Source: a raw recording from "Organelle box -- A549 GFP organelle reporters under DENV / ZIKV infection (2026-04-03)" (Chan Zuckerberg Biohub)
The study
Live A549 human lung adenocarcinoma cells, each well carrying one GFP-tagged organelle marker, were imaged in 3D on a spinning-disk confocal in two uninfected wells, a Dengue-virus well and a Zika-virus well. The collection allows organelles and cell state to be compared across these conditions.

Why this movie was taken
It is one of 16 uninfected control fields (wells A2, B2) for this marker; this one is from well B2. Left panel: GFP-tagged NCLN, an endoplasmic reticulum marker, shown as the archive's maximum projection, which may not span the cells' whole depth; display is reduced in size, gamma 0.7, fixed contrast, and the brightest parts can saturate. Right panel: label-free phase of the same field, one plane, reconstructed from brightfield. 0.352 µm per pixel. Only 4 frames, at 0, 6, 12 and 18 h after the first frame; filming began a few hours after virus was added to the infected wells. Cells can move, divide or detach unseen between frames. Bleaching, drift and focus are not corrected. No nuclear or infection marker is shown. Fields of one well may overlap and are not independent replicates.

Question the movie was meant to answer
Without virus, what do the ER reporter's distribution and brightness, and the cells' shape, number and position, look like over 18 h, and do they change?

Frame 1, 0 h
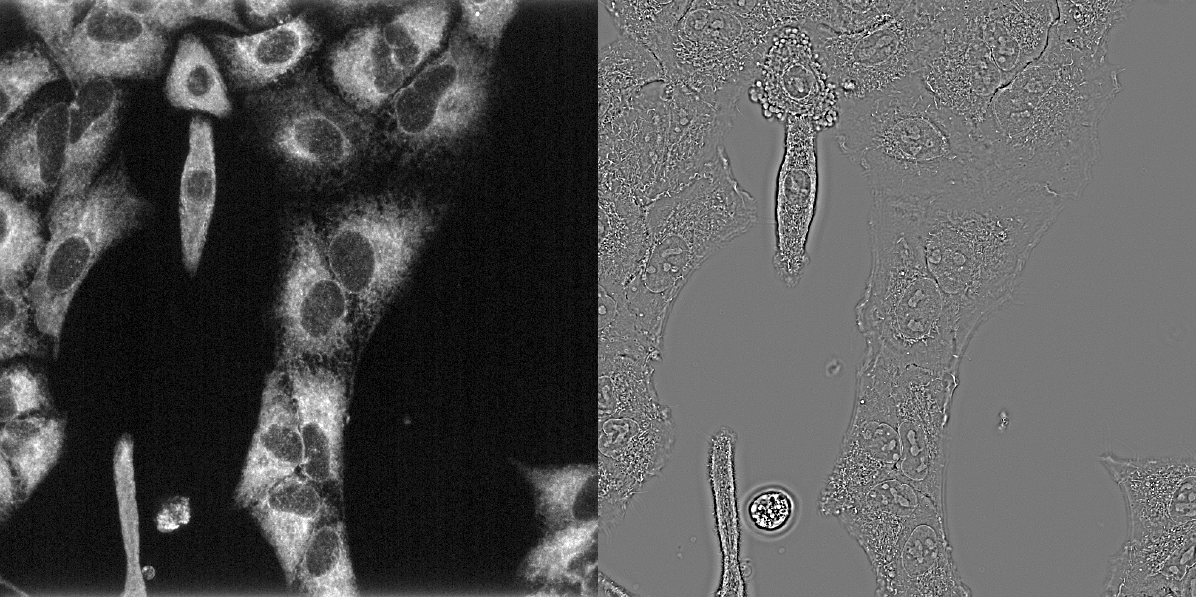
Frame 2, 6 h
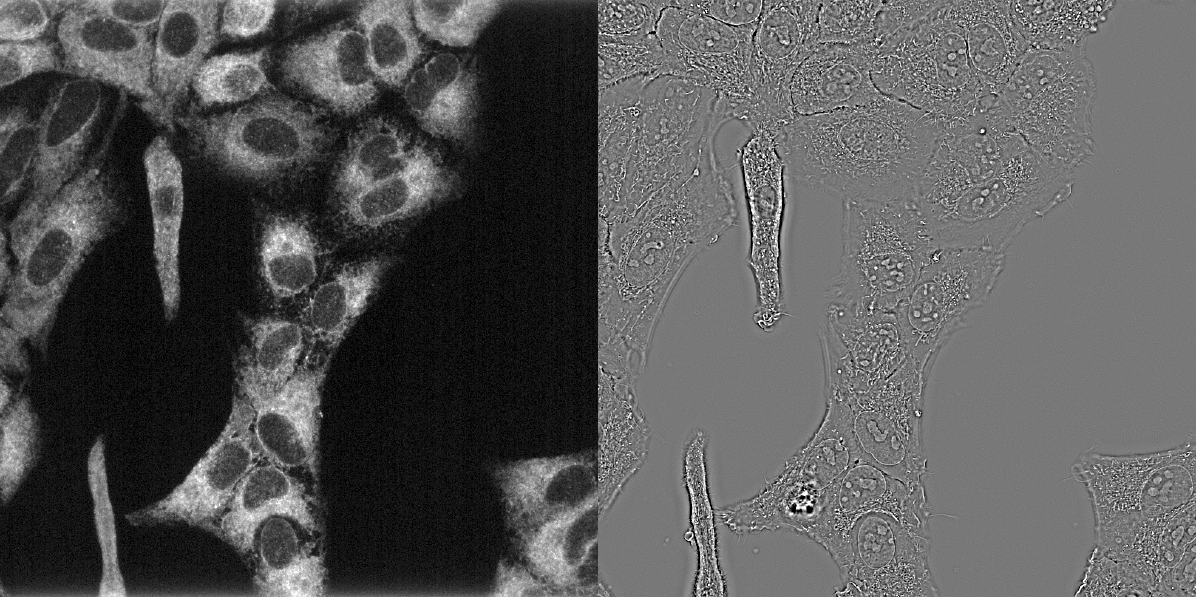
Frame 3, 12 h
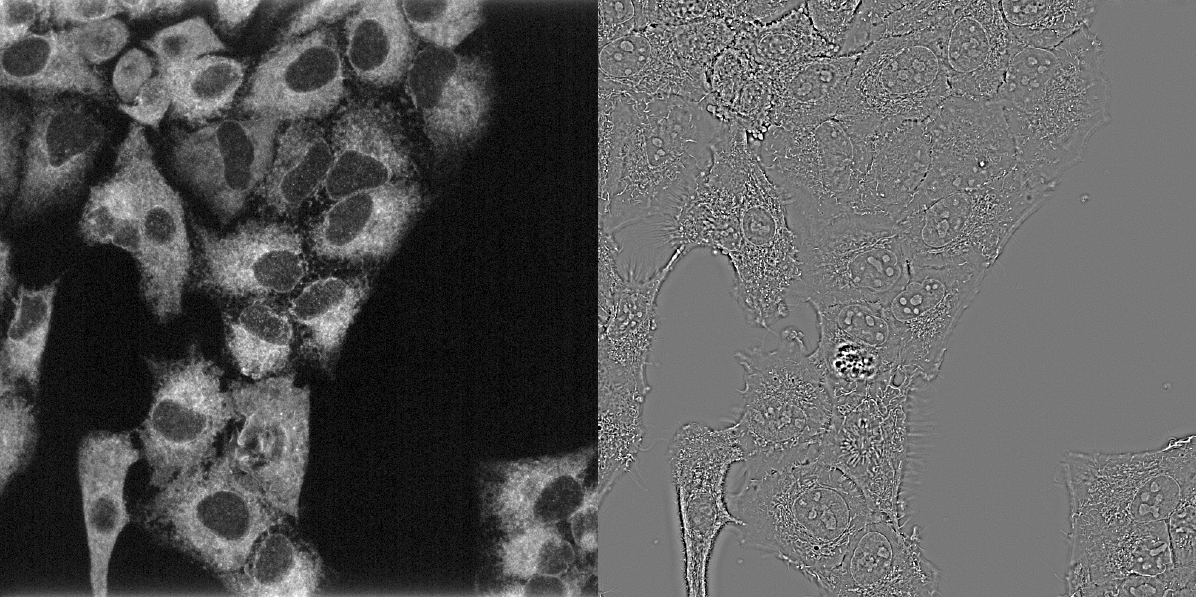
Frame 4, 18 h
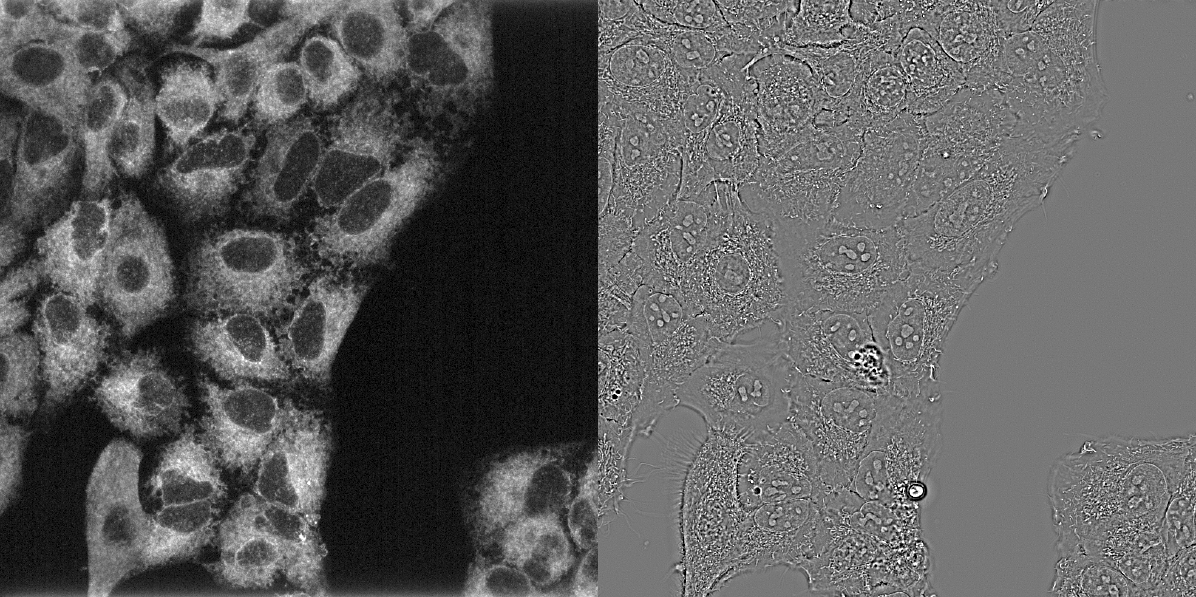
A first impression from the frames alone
Cells with even NCLN and a weak nuclear rim seem to keep that ER pattern after they spread. Seen: both spindle cells have an even NCLN signal and a nucleus without the sharp bright rim of their neighbours. At 12 h and 18 h the broad cells in their places have the same even signal, a rounder nucleus with a soft edge and no lacy ER border, although touching neighbours are strongly graded. Known: thick or rounded cells project as more uniform, and ER sheets normally concentrate near the nucleus along microtubules. Inference: if thickness alone made the signal even, spreading should have brought back the gradient. Its persistence suggests a lasting state, such as altered sheet-to-tubule balance or microtubule organisation, or a GFP fragment no longer tied to the ER. These cells may still be thicker than their neighbours, and identity is inferred from position.

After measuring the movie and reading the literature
One narrow cell shows an ER rim after spreading
Of two narrow cells said to keep an unusual endoplasmic reticulum pattern after spreading, one (1 of 1 that clearly flattened) then had a nuclear rim like its neighbours' while its fine texture stayed even, and the other still looked thick, so a lasting altered state is not shown.

What cannot be tested comes first. There are no z-stacks, so height, single-plane ER and continuous identity are unmeasured. Height is judged only from the phase fringe at free cell edges.

The first reader proposed that two spindle cells keep an even ER signal and weak nuclear rim after spreading, and that thickness therefore cannot be the cause. The lower spindle has no nucleus in the field at 0 or 6 h, so a before-and-after rim comparison exists for one cell only.

In that upper cell the rim does not stay weak. It is below all 10 and all 12 neighbours at 0 and 6 h, and above 4 of 13 and 5 of 20 at 12 and 18 h. The narrow spindle allows only measurements along its axis; using axis rays in every frame gives the same change, 0.93, 0.92, 1.05, 1.02. Over the same interval its phase fringe falls from 108 to 31, the range of flat neighbours. The lower cell still has no rim (0.95, 0.89), but its fringe is 64 and 56, higher than all 40 neighbour cell-frames with enough rays. It has widened without clearly flattening. So 1 of 1 flattened cell shows an ordinary rim, and the cell that still lacks one is not a test of the claim.

More widely, weak rims occur in 6 of 11 thick cell-frames from five cells, against 1 of 40 flat neighbour cell-frames. These counts repeat cells.

Several results go against a simple thickness account. Five of 11 thick cell-frames keep a rim. In the other movies 14 of 124 automatically traced flat cell-frames lack one. Rim and fringe are uncorrelated over 168 cell-frames. The gradient does not decide: the upper cell's mid/inner ratio falls, but outer/inner does not change, and neighbours cover the whole range. Most important, its signal near the nucleus remains the most even in its frame at 12 and 18 h. That part of the observation stands, for one cell.

Maximum projection could have produced the missing rim: in a tall cell, ER above and below overlaps the nuclear edge, and a slab may miss part of the cell. It could also smooth texture. I put shape and projection at about 60%, a time-dependent small-nucleus or adhesion state at 20%, and a lasting ER state at 12%. The cause is untested throughout.

The record has no paper. The nearest paper opened, PMC12527913, links ER form to edge curvature at epithelial gaps. What is left as new is one cell with even texture, too little to claim a cell state.

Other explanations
1. Lasting altered sheet/tubule balance or microtubule organisation (about 12%). For: U's evenness persists in 2 of 2 spread frames; L has no rim in 2 of 2. Against: U's rim is in the neighbour range in 2 of 2 spread frames; L still looks thick. No tubulin or second ER marker.

2. Small-nucleus, recently adherent or stressed cell state, changing with time rather than with height (about 20%). For: nuclear radius is 4.1-6.0 µm in U and 5.3-5.6 in L against medians of about 7; rim rises weakly with radius (rho 0.23, p 0.003, non-independent cell-frames). Some flat cells lack a rim (14 of 124). Untested.

3. Soluble GFP fragment (about 3%). Free GFP should enter the nucleus (established knowledge). Nucleus/cytoplasm ratio of U (0.34, 0.31) and L (0.29, 0.31) is within the neighbour range at 12-18 h; at 0 h U's 0.41 is higher than 9 of 10 neighbours, which is mildly for it or for out-of-focus signal above and below the nucleus.

4. Mistaken identity over 6 h gaps (about 15% per cell, separate from the above). U: nuclear position shifts about 25 px between 6 and 12 h. L: tip and position only.

5. Acquisition artefact. Saturation is negligible. A global focus or bleaching change would not separate neighbours in one frame.

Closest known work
PMC12527913 (opened, passages only): the nearest paper opened. Same: ER morphology depends on cell geometry at epithelial gaps, with tubules at convex and sheets at concave edges; sheet markers are otherwise perinuclear. Differs: MDCK cells, super-resolution, edge curvature; the passages read do not treat spindle cells, nuclear-rim contrast or persistence. Left as new: only one cell whose fine texture stays even, with no cause tested.

PMC8327139 (not opened; abstract start). Same: NOMO levels change ER sheet morphology; NOMO forms a complex with nicalin (abstract of PMC7505659, not opened). Differs: experimental manipulation.

PMC9136127 (not opened; abstract start). Same: ER sheet shape and distribution change. Differs: RHBDL4 overexpression or knockout.

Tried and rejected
Automatic nucleus detection missed the spindle nuclei, so hand seeds were used. Seed snapping drifted into background for several cells in the other movies; those values were discarded after viewing the overlays. From field 1_3, six cell-frames of the spindle pair were kept; the 18 h nucleus was dropped because its contour ran inside the nucleus (rim 0.73, which would have favoured my reading). Gradient was tried as a test and rejected: neighbours vary too widely. Pooled rim-fringe correlation was null. Matched axis rays and thick-versus-flat counts were added as a final check.

